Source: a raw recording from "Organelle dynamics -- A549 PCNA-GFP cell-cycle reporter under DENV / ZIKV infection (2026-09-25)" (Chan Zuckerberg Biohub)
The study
Live A549 human lung adenocarcinoma cells, endogenously tagged with PCNA-GFP (a cell-cycle reporter that marks DNA replication foci in S phase), were left uninfected or infected with Dengue or Zika virus at MOI 5. Cells were seeded at 70,000 per well and imaged in 3D on the mantis correlative label-free and light-sheet microscope.

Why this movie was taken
It is one of 33 fields of the uninfected control, collected for comparison with the infected wells; nobody chose it for what it shows. Left panel: PCNA fluorescence (white). Right panel: label-free phase of the same field, one plane. 91 frames, 30 min apart, from 3 h to 48 h after the other wells were infected; 0.227 µm per pixel. No virus was added here, and no channel reports infection. Fluorescence is a projection that may not span the cells' whole depth, reduced in size and shown at gamma 0.55 with fixed contrast, so the brightest parts can saturate. Bleaching, drift and focus are uncorrected. Fields of one well can overlap, so they are not independent replicates.

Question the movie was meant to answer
Without infection, how do PCNA signal and cell appearance behave over these 45 h, as a baseline for the infected wells?

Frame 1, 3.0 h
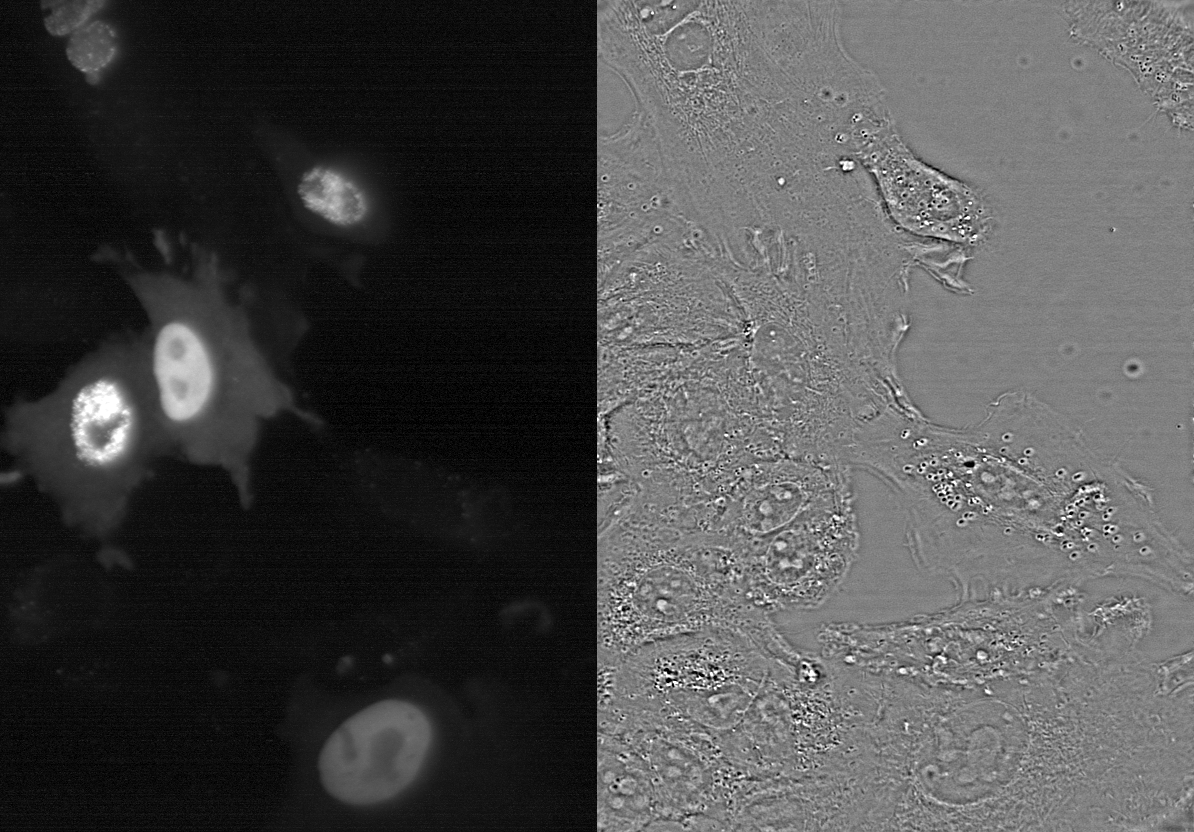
These A549 cells are cycling without virus, and PCNA-GFP shows which of them are copying their DNA. PCNA is a ring-shaped clamp that holds DNA polymerases on the template. In S phase it concentrates at replication sites as foci, while in G1 and G2 it is spread through the nucleoplasm and largely excluded from nucleoli. The control asks how often cells enter S phase, divide or die, and how their appearance drifts over 45 h without infection.

The cells are out of step with one another. Two are clearly in S phase: one within the sheet, its nucleus packed with foci around a dark nucleolar area, and a smaller one at the sheet's free edge. A pair of dim nuclei near the top also carries spots, probably replication foci. Two others have smooth PCNA with dark nucleoli, so they are in G1 or G2; the large nucleus at the bottom might be G2 or polyploid, but one frame cannot decide.

Phase shows many more nuclei than PCNA does, so numerous cells have little detectable reporter, perhaps because they are untagged, express it weakly or are not cycling. The cells are spread and attached beside open substrate, and several contain perinuclear droplets or vesicles, so granularity here is not a sign of infection.

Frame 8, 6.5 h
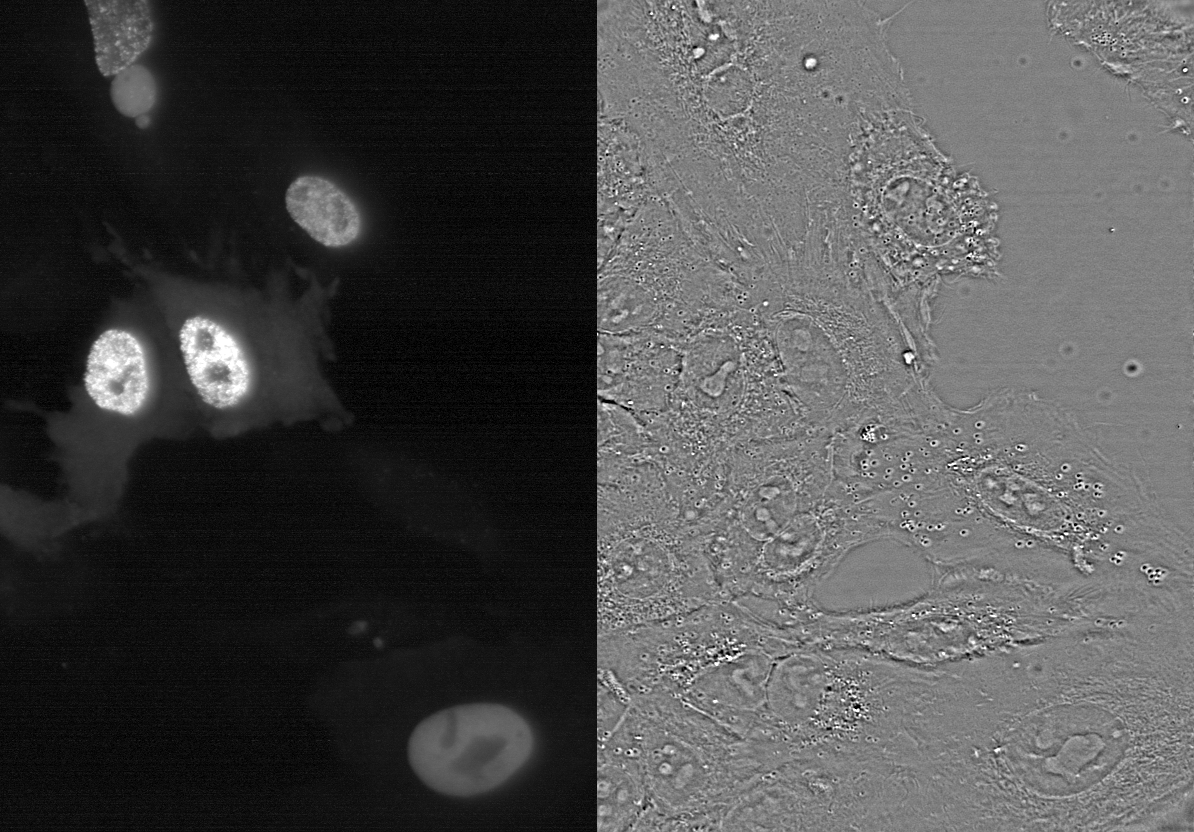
The brightly labelled cell whose PCNA was smooth has entered S phase, so it was in late G1 rather than G2. Its PCNA is still diffuse at 4.0 h; fine foci appear at 4.5 h, fill the nucleoplasm around two nucleoli by 5.0 h and persist at 6.5 h. Underneath, CDK and DDK activity probably fired licensed origins, and clamp loaders placed soluble PCNA onto the new forks.

Its neighbour stays in S phase throughout, its coarse foci becoming finer and more evenly spread. The edge cell flattens and its nucleus widens while its foci fade into a fine mottled texture. It may be progressing through S, but flattening could also change how the foci project.

The rounder of the dim upper nuclei begins with large foci along its rim and loses most of them by about 5 h, keeping only pinpoints. The nucleus touching it stays sharply focal, so the end of S phase is likelier than a focus change. The small round body beside it, present from the start, could be a bleb or a micronucleus.

The large lower nucleus remains smooth, so its stage is still open. Spreading cells have enclosed part of the open substrate, and I see no division.

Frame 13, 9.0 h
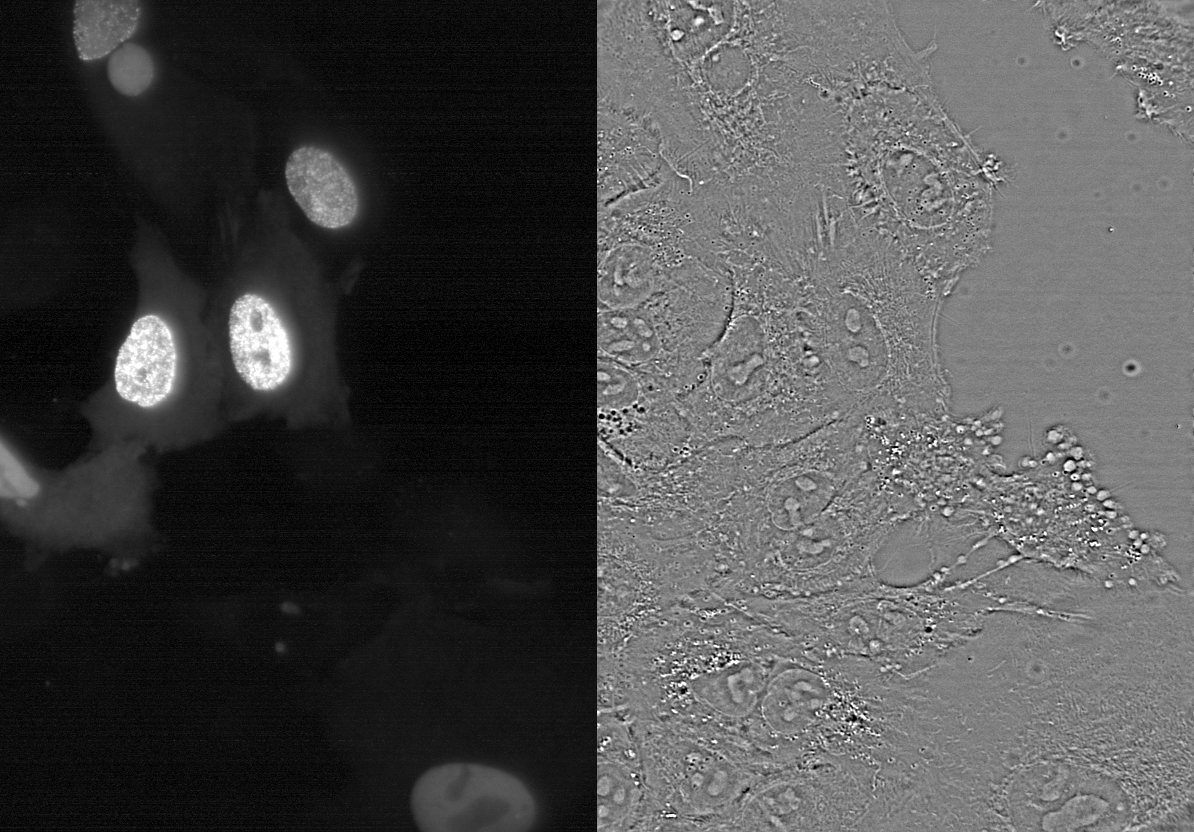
The droplet-laden cell at the free edge suddenly gives up its spread shape. Its nucleus and nucleoli are clear at 7.5 h; by 8.5 h it has pulled into a compact body with retraction fibres still attached, and by 9.0 h it is elongated and covered with blebs. Actomyosin contraction probably drives this, with blebs forming where membrane detaches from the cortex. Apoptosis could explain it, but so could mitotic rounding followed by blebbing at cytokinesis. The cell's PCNA is too faint to show chromatin, so whether it breaks up or respreads as two cells should decide.

Both bright cells remain in S phase, with foci throughout, so the later entrant has been replicating for at least 4 h. They draw apart while still replicating. The flattened edge cell keeps its fine mottling, so it has probably not left S phase. The large nucleus stays smooth, and neighbours narrow the enclosed gap.

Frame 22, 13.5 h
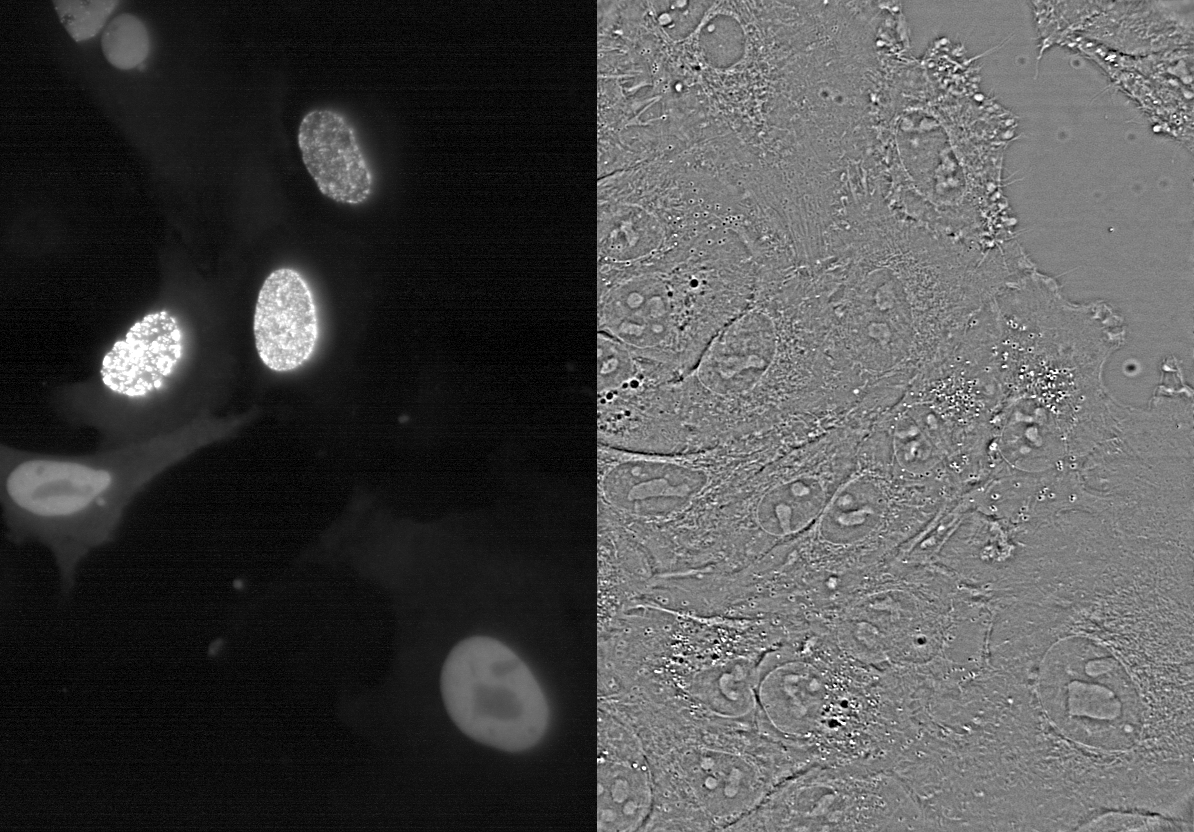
The blebbing edge cell was dividing, not dying: by 10.0 h two droplet-laden bodies are respreading in its place, and by 13.5 h each has a flat nucleus with nucleoli. The blebs therefore fit cytokinesis, and the cytoplasmic droplets went to both daughters. As the cells respread, the enclosed gap disappears. Another cell rounds up near the bottom at 10.0 h and is no longer round by 10.5 h, perhaps a second mitosis.

The bright cells move through S phase in sequence. The one already replicating at 3 h gathers PCNA into fewer, larger foci from about 12 h, probably late-replicating heterochromatin; its nucleus also becomes notched. The later entrant gains foci around its rim and over its nucleoli, suggesting mid-S. The dim edge cell's mottling resolves into sharp foci, some peripheral, so it is still replicating. The larger of the two dim upper nuclei finishes: its foci coarsen by 9.5 h and shrink to specks by 10.5 h, while the round nucleus beside it stays smooth. The two touch within one faint cytoplasm, so this may be a binucleate cell now in G2.

The large nucleus stays smooth after 10.5 h, long for an ordinary G2; prolonged G1 or arrest is likelier.

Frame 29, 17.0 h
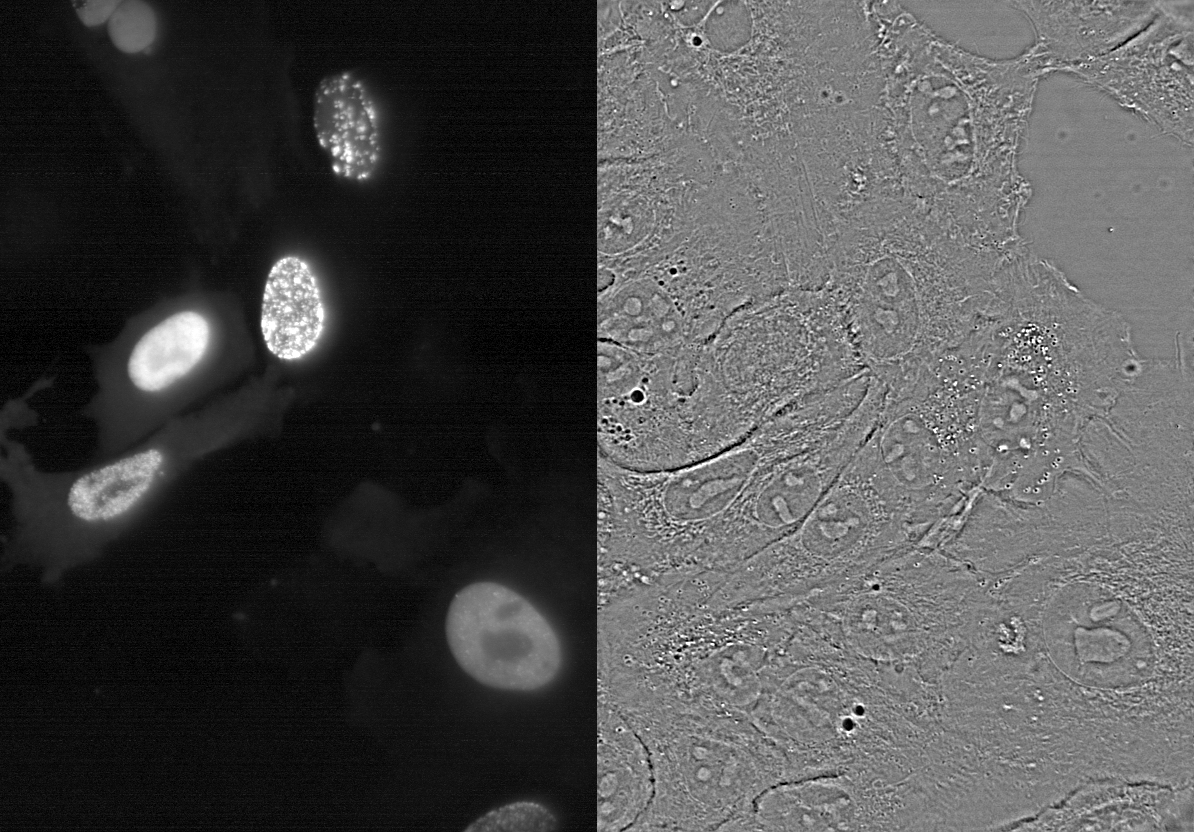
The cell that has been replicating since the movie began finishes S phase. Its large foci persist at 14.5 h but are gone by 15.0 h, leaving PCNA diffuse around dark nucleoli. This supports the late-S reading: the last forks probably terminated and unloaders released the clamps, so the cell is now in G2 after at least 11.5 h of S phase. Its nucleus loses the notch and, by 17.0 h, its nucleoli are indistinct in both PCNA and phase. It may be approaching mitosis, or thickening out of focus.

The cell below it starts replicating: its smooth PCNA becomes finely speckled at 14.0 h and clearly focal by 14.5 h, so it had been in G1. The other bright cell's foci enlarge, while those of the dim edge cell become fewer and stand out from a darker nucleoplasm, consistent with late S. Edge cells meet across the open substrate, isolating part of it. The large nucleus still lacks clear foci.

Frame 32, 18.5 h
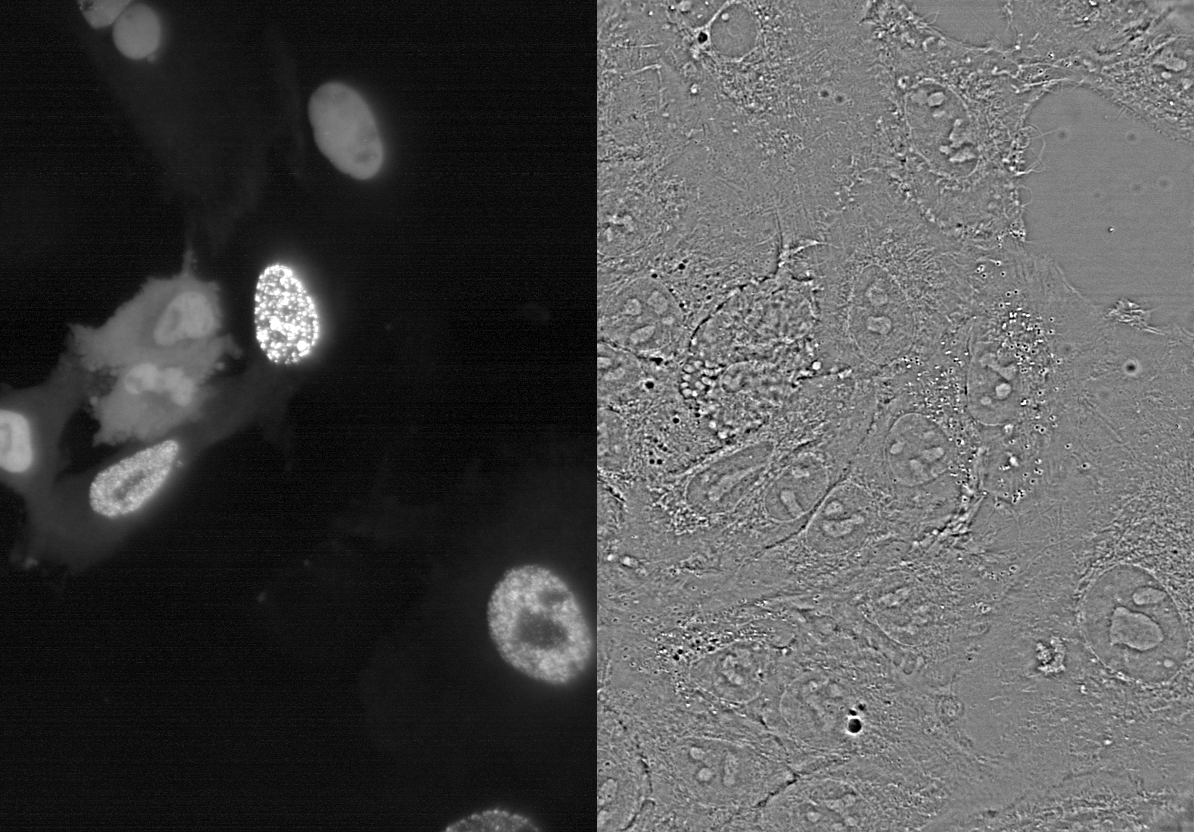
The cell that finished S phase first now divides, so its fading nucleoli at 17.0 h marked the approach to mitosis. At 17.5 h it is round, and its PCNA fills the whole cell because the nuclear envelope has broken down. The dark bar across its middle is probably the metaphase plate seen edge-on, with condensed chromosomes excluding PCNA. By 18.0 h a cleft separates two daughters. By 18.5 h they are respreading and PCNA is concentrating in their nuclei, as import resumes through rebuilt envelopes. The lower daughter's nucleus is lobed, perhaps because its chromatin is still decondensing. G2 lasted only about 2 h.

The dim edge cell loses its last foci by 17.5 h and becomes smooth, so it ends an S phase of at least 14 h.

The large nucleus fills with foci at 17.5 h and keeps them. This rules out permanent arrest and supports a long G1, or a G1-like state if the cell is polyploid. The other two bright cells are still replicating.

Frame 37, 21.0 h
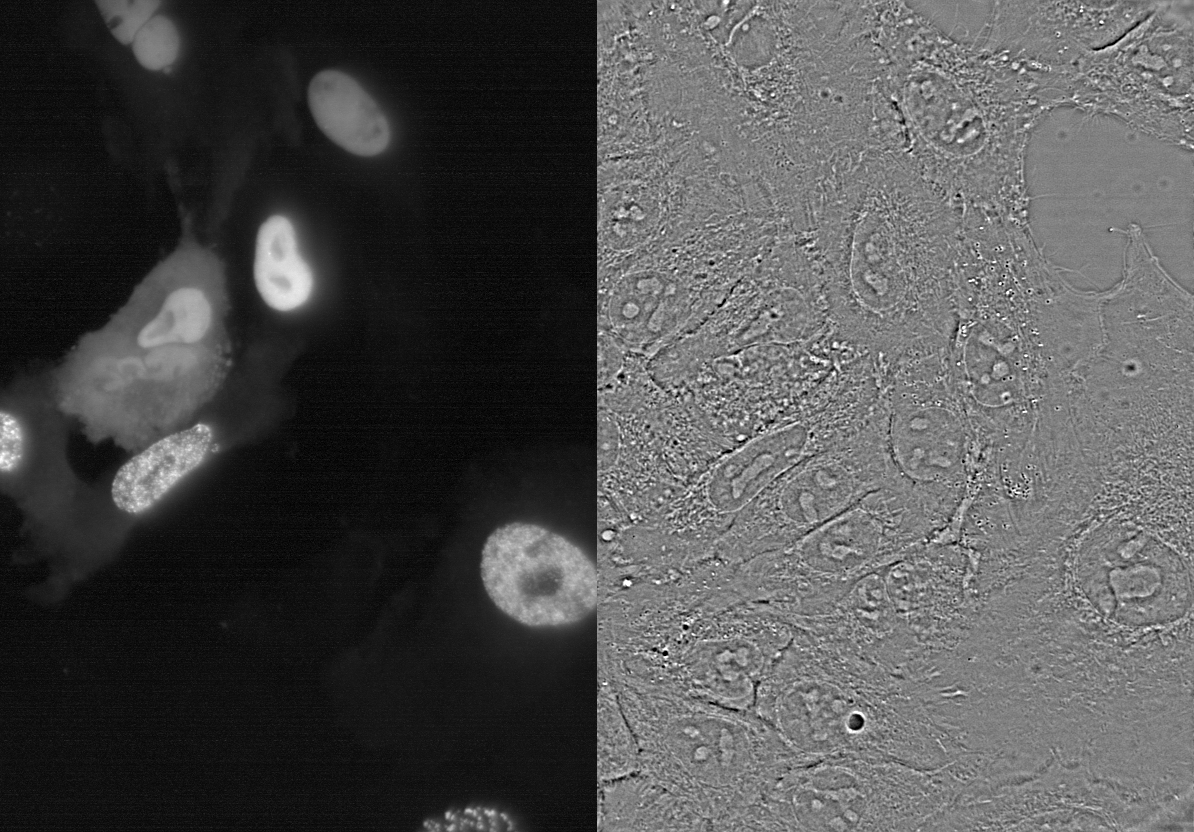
The later entrant completes S phase. Its PCNA gathers into ever larger, fewer clusters until, at 20.0 h, they stand against a brighter nucleoplasm; by 20.5 h PCNA is essentially smooth around dark nucleoli. The last forks are probably finishing and releasing clamps into the soluble pool. Its S phase lasted about 15–16 h.

The recent daughters diverge. The upper keeps PCNA in one nucleus, but the lower's stays in several lobes until 20.5 h, then loses most of its contrast by 21.0 h as that daughter's cytoplasm brightens. Nuclear envelope rupture probably released PCNA, although failed import is possible. The persistent lobes weaken my decondensation explanation and favour faulty segregation or envelope assembly.

A cell with almost no reporter contracts at 19.5 h, blebs at 20.0 h and respreads by 20.5 h, probably as two daughters, so low PCNA need not mean quiescence. The left-edge cell gains foci by 21.0 h, entering S phase, while the dim edge cell remains smooth, giving it a longer G2 than the first divider's.

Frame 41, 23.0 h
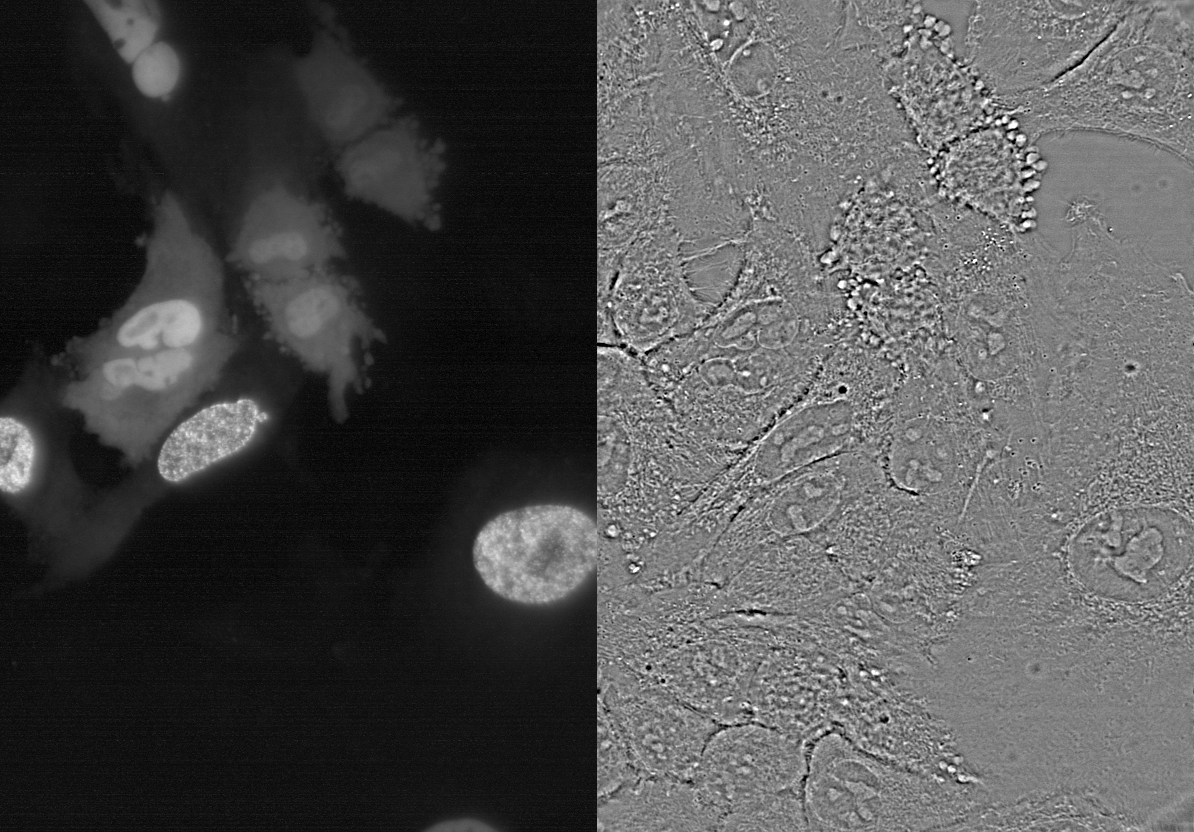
Two labelled cells complete G2 and divide almost together. The later S-phase entrant still has nucleoli at 21.5 h. By 22.0 h they have disappeared, probably dismantled in prophase, while PCNA remains nuclear. At 22.5 h the rounded, blebbing cell has PCNA throughout, so its envelope has broken down; by 23.0 h two daughters are reimporting PCNA. Its G2 lasted about 2 h, like the first divider's. The dim edge cell rounds at 22.5 h and forms two blebbing daughters by 23.0 h, after roughly 5 h in G2.

Two neighbouring cells near the bottom with little reporter round one after the other. The first is round at 22.0 h and spread as two bodies by 22.5 h; the second is round at 22.5 h and blebbing by 23.0 h, so both are probably mitoses. The coarse foci at the lower edge shrink to specks by 21.5 h, marking another S-phase exit.

The abnormal lower nucleus regains PCNA contrast, consistent with envelope resealing and renewed import. It now lies against its sister's nucleus. At 21.0 h only its own half of the cytoplasm had turned granular, and a cleft parted the daughters at 18.0 h, so two overlapping cells are likelier than regressed cytokinesis. The large nucleus and two other labelled cells continue replicating.

